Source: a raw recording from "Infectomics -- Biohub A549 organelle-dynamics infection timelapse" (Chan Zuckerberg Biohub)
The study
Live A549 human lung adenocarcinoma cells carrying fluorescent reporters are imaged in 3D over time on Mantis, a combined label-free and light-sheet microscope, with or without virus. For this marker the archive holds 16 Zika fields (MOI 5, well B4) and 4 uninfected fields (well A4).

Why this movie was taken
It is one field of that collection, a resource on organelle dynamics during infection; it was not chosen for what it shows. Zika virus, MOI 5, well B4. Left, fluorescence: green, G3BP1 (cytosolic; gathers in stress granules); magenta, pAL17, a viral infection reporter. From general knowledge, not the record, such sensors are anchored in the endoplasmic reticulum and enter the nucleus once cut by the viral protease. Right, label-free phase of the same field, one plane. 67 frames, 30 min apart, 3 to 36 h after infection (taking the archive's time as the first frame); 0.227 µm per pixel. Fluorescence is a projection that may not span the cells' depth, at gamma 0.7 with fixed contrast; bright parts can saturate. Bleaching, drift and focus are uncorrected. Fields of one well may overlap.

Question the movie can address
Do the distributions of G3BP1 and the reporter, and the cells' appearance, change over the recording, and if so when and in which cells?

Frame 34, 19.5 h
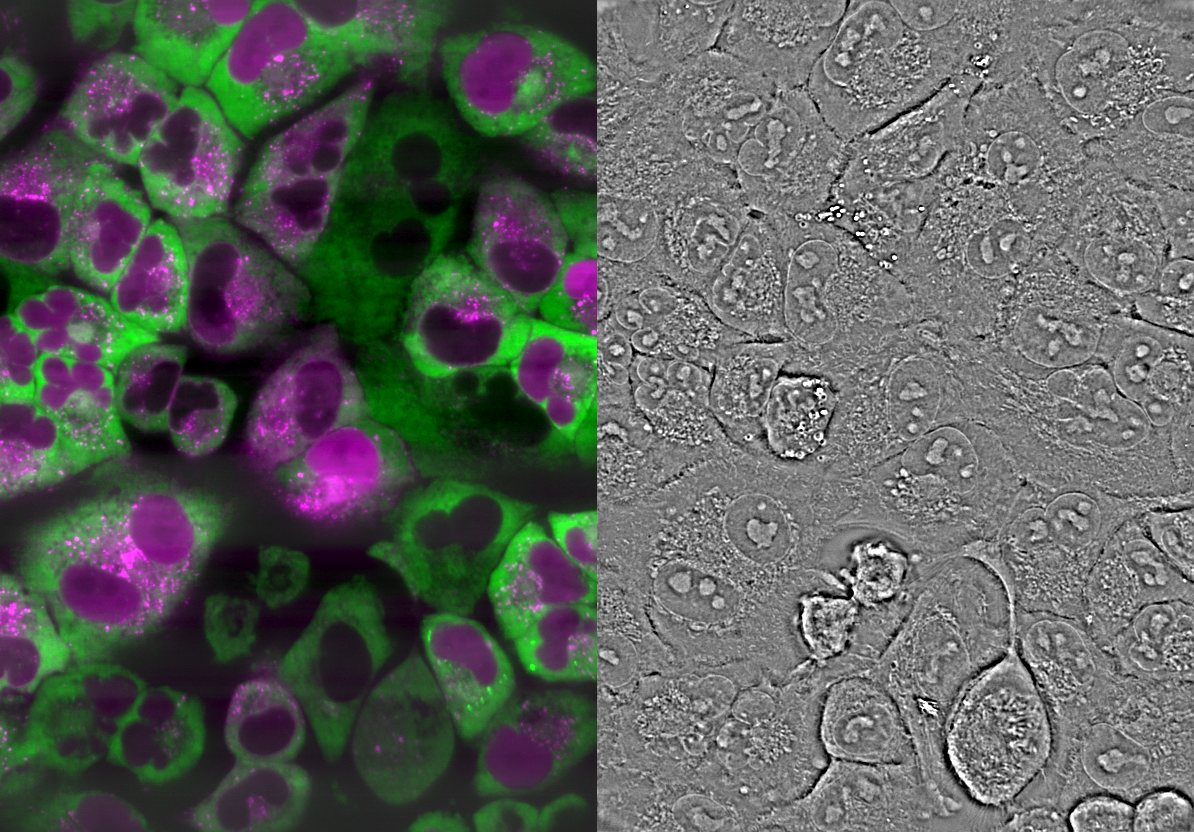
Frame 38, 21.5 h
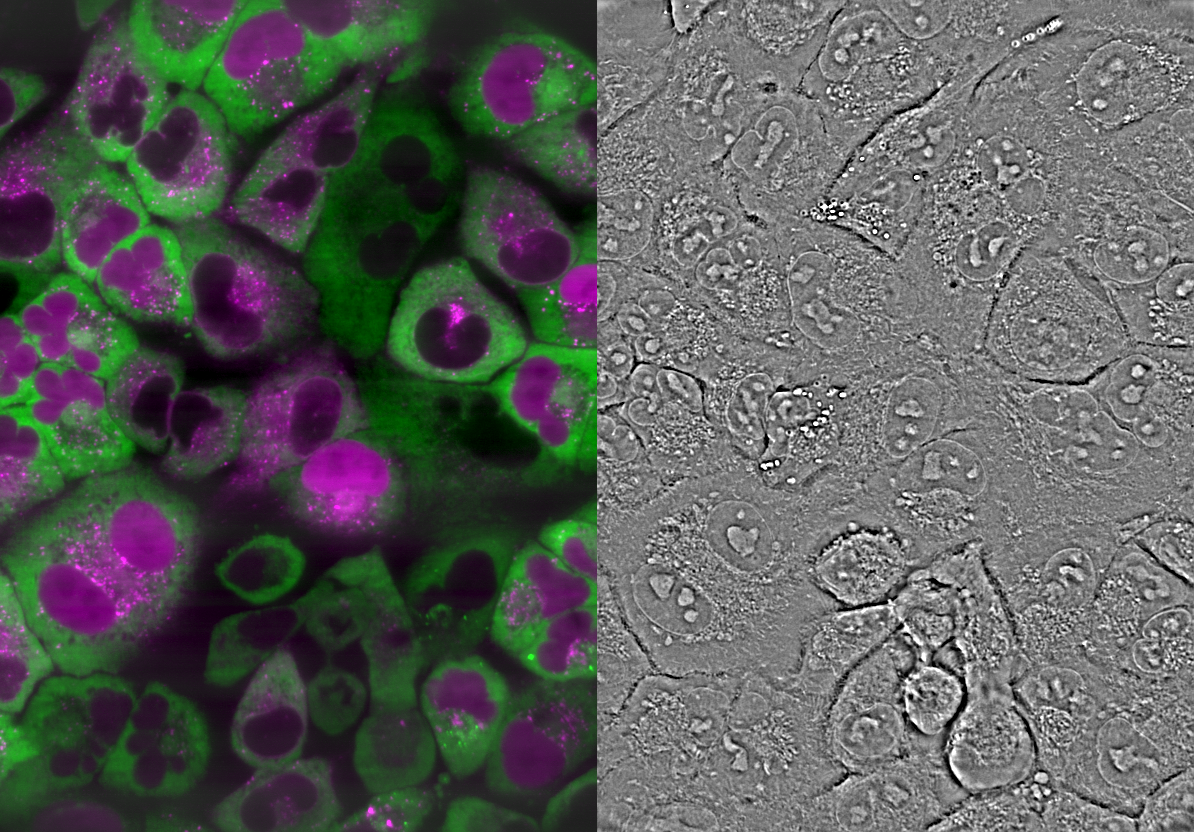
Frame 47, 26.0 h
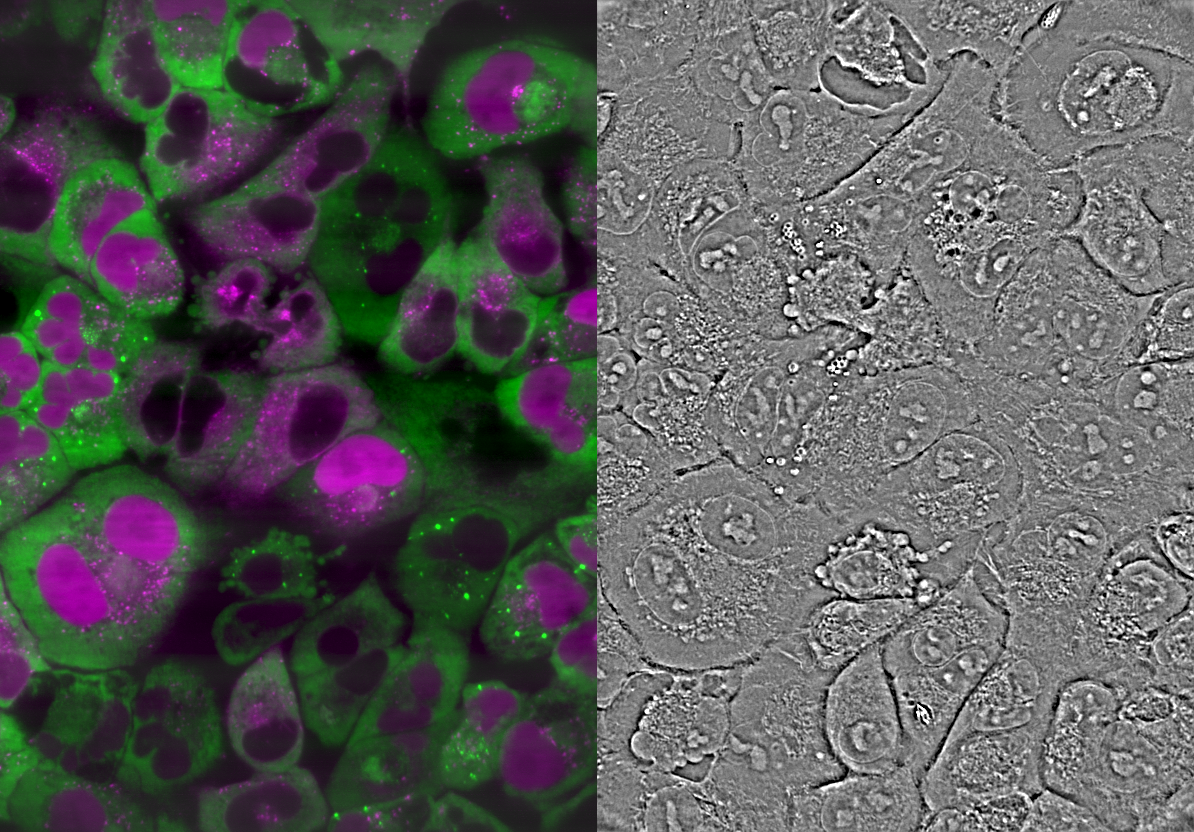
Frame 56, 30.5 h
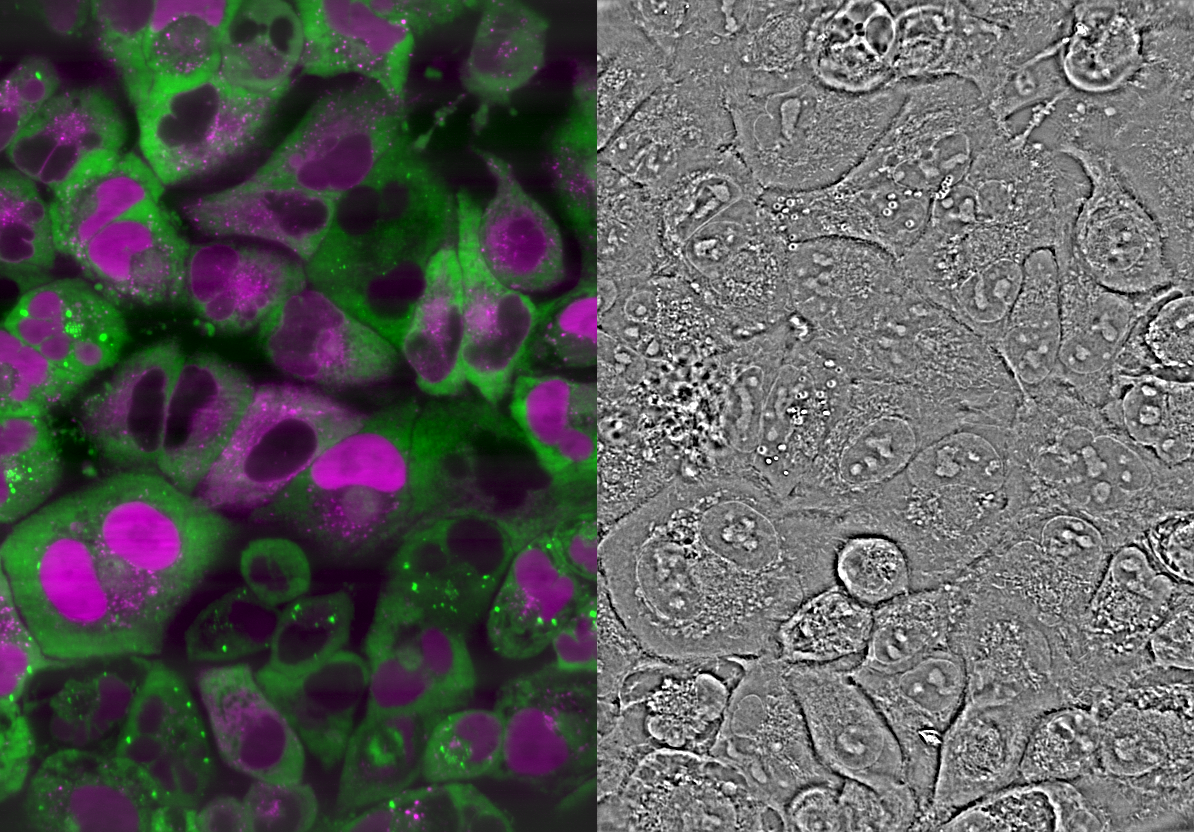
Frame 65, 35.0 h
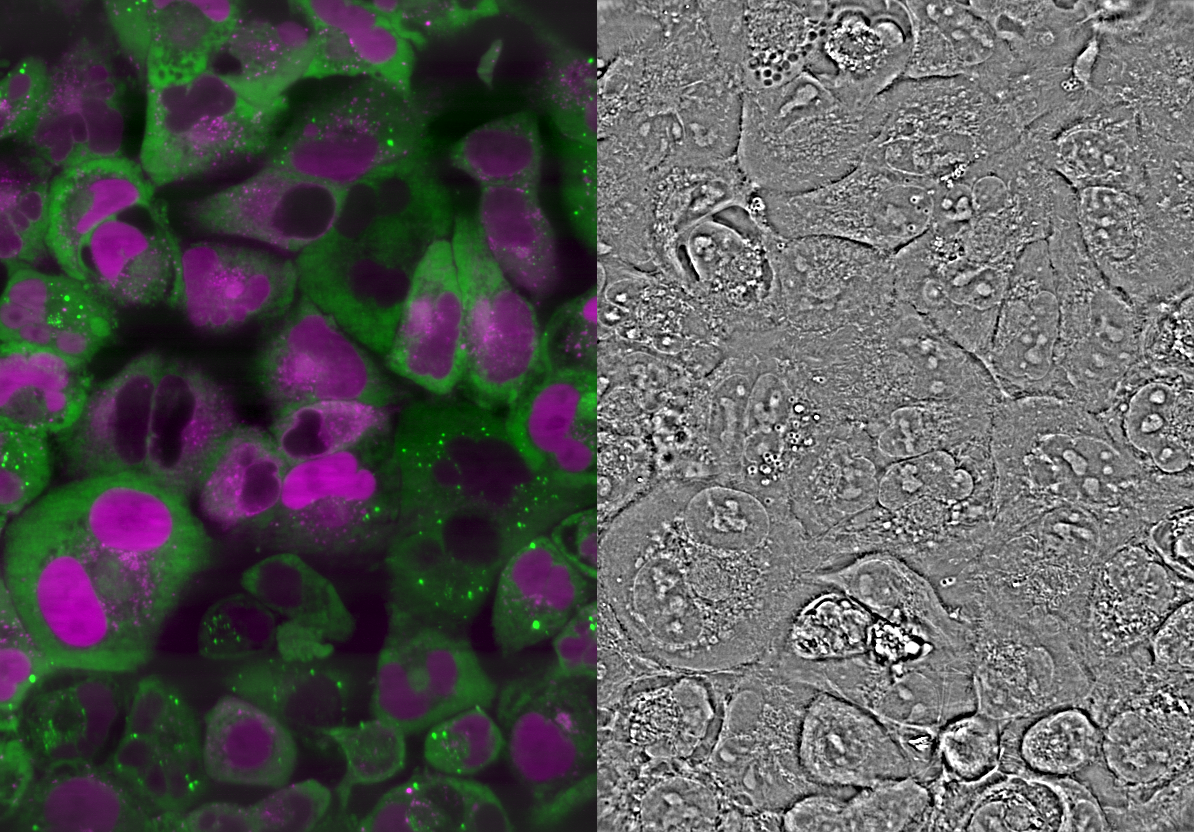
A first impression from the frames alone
A recurring round, G3BP1-containing zone sits against or inside the nuclear notch of cells with nuclear reporter. Seen: the summary describes this zone in the upper right cell and one neighbour of the heart-nucleus cell, but a similar smooth, mixed G3BP1/reporter body also appears in the edge cells (from about 19 h), under the lower central nucleus (about 19-28 h) and beside the nuclei of the upper-left pair (about 21.5-36 h). Each lies against or indents the nucleus and is distinct from the bright reporter puncta. Known: flaviviruses gather ER into perinuclear replication compartments, and G3BP1 fractionates with Zika replication complexes [PMC6613768]. Inference: the zone may be a live, label-independent mark of the replication compartment, and its pressure could deform the nucleus. A plain Golgi/ER or centrosomal cluster is the main alternative, especially where the nucleus is already lobed.

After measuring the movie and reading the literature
Some Zika-infected cells build a disc beside the nucleus
In a minority of sampled Zika-infected cells (8 of 31 cell pictures, against 0 of 34 uninfected) a sharply edged disc lies against the nucleus, resembling the viral factory already described by others, but no stain was available to prove what it is.

What the discs are made of could not be tested: no stain for viral RNA, viral protein, ER or Golgi exists here, and all infected fields come from one well. The identity below is therefore inferred.

Zika virus gathers the endoplasmic reticulum into a factory beside the nucleus. The first reader proposed that round juxtanuclear zones in this movie are that compartment, marked by G3BP1. Zones are present: 7 of 8 cells followed show a bordered disc against the nucleus with puncta at its rim; one does not. In the upper right cell it appears at 15-15.5 h, where only puncta lay before.

Uninfected cells also have juxtanuclear clusters and lobed nuclei. In shuffled crops with nuclei masked, definite discs came to 8 of 31 in Zika and 0 of 34 in controls (p=0.0016). Adding doubtful cases gave 9 of 31 against 8 of 34 (p=0.78). After removing recognised, granule-revealed, doubtful and probably repeated crops, 4 of 27 against 0 of 34 remain (p about 0.03). Only the sharp form favours infection, and 23 of 31 crops lack it.

Three parts of the claim weaken. G3BP1 is not a shared mark: it exceeds cytosol in one measured cell (at most 2.8-fold, probably overestimated) and is about 0.3-fold in two. Timing is not uniform: the disc coincides with nuclear reporter entry in two of four cells and follows it by hours in two, and an automatic nuclear ratio did not separate zone crops from others. Nuclear deformation by pressure is untested: concave nuclei rose in two of three Zika movies and neither control, but not in the main movie, and the upper right nucleus was lobed beforehand.

The projection has no depth information, so overlap could blur borders and change apparent G3BP1 content. It is unlikely to create the disc, which moves with its cell for hours.

The nearest known result is PMC8699624, which describes a Zika compartment beside a bean-shaped nucleus in 23% of infected cells at 12 h and 79% at 24 h. PMC10754076 filmed its assembly, and PMC6613768 placed G3BP1 with viral dsRNA. I put the replication compartment at 75% and an ordinary Golgi or centrosomal cluster at 18%. In what I read, only the variable G3BP1 content is new, from three measured cells. Staining for dsRNA, NS3 and Golgi, with counts across independent wells, would decide. The record has no paper.

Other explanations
1. Ordinary Golgi/ER/centrosomal cluster beside a lobed nucleus: about 18% as the full account. For: uninfected movies show juxtanuclear reporter clusters with paler G3BP1 in notches; 8/34 control crops scored 'possible', vs 1/31 Zika. Against: 0/34 controls had a sharp disc, and puncta leave the interior as the disc forms in the upper right cell. The disc may form around this existing site, as the known compartment does around the centrosome.
2. Aggresome or general ER collapse in dying cells: about 5%. For: the upper right cell rounds up by frame 56. Against: its zone precedes this by more than 12 h.
3. Projection overlap with another cell or a nuclear lobe: about 2%. For: the image is a projection with no depth information. Against: the zone travels with its cell for hours; in the lower central cell its reporter falls while nuclear reporter rises.
4. Sub-claim that the zone's pressure deforms the nucleus: untested, about 40% for some cells. For: concave nuclei rose in 2 of 3 Zika movies and 0 of 2 controls. Against: no change in the main movie, and the upper right nucleus was lobed beforehand.

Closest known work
Nearest: PMC8699624 (opened, passages): Zika viroplasm in SNB19 cells, toroidal or spherical ER compartment beside the nucleus, 23% at 12 h and 79% at 24 h, nucleus bean-shaped. Same place, shape and approximate timing. Differs: fixed stained cells for the counts; no G3BP1 or protease reporter in the passages read.
PMC10754076 (opened, passages): live imaging of ER clusters converging into perinuclear compartments from about 16 h in HeLa cells, NS proteins confirmed. No G3BP1 or nuclear reporter in the passages read.
PMC13517270 (opened, passages): NS3 alone builds a similar structure; Golgi at the surface, centrosome associated.
PMC6613768 (opened, passages): in Huh7 at one day, G3BP1 strongly colocalises with dsRNA and copurifies with replication complexes. No time course or G3BP1-poor compartments in the passages read.
PMC9640912 (opened, passages): ER-anchored protease reporter in live dengue infection, nuclear entry from about 8 h, linked to ER expansion.
PMC10830107 (opened, passages): G3BP1 condensates and disrupted replication organelles; G3BP1 excluded from the SARS-CoV-2 organelle.
PMC7381349 (opened, searched terms had no match).
LEFT AS NEW, in what I read: only the cell-to-cell difference in G3BP1 content of such zones in live A549 cells.

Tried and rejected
First shuffled sheet (G3BP1 and phase only) was too poor to score and not used. Several hand-placed cytosol ROIs missed the cytosol and were discarded after viewing placements, with the dependent ratios of a check. Phase SD inside the zone gave no consistent fall. The automatic nuclear/ring reporter ratio did not separate zone crops (0.69-4.4) from others (0.44-6.2), so a link between zones and nuclear reporter across cells was not shown. Crop 51, scored definite at frame 44, on follow-up showed reticular reporter and no clean disc, with nuclear reporter only from about frames 54-66; probably a false positive. Onset order over many cells was not measured.

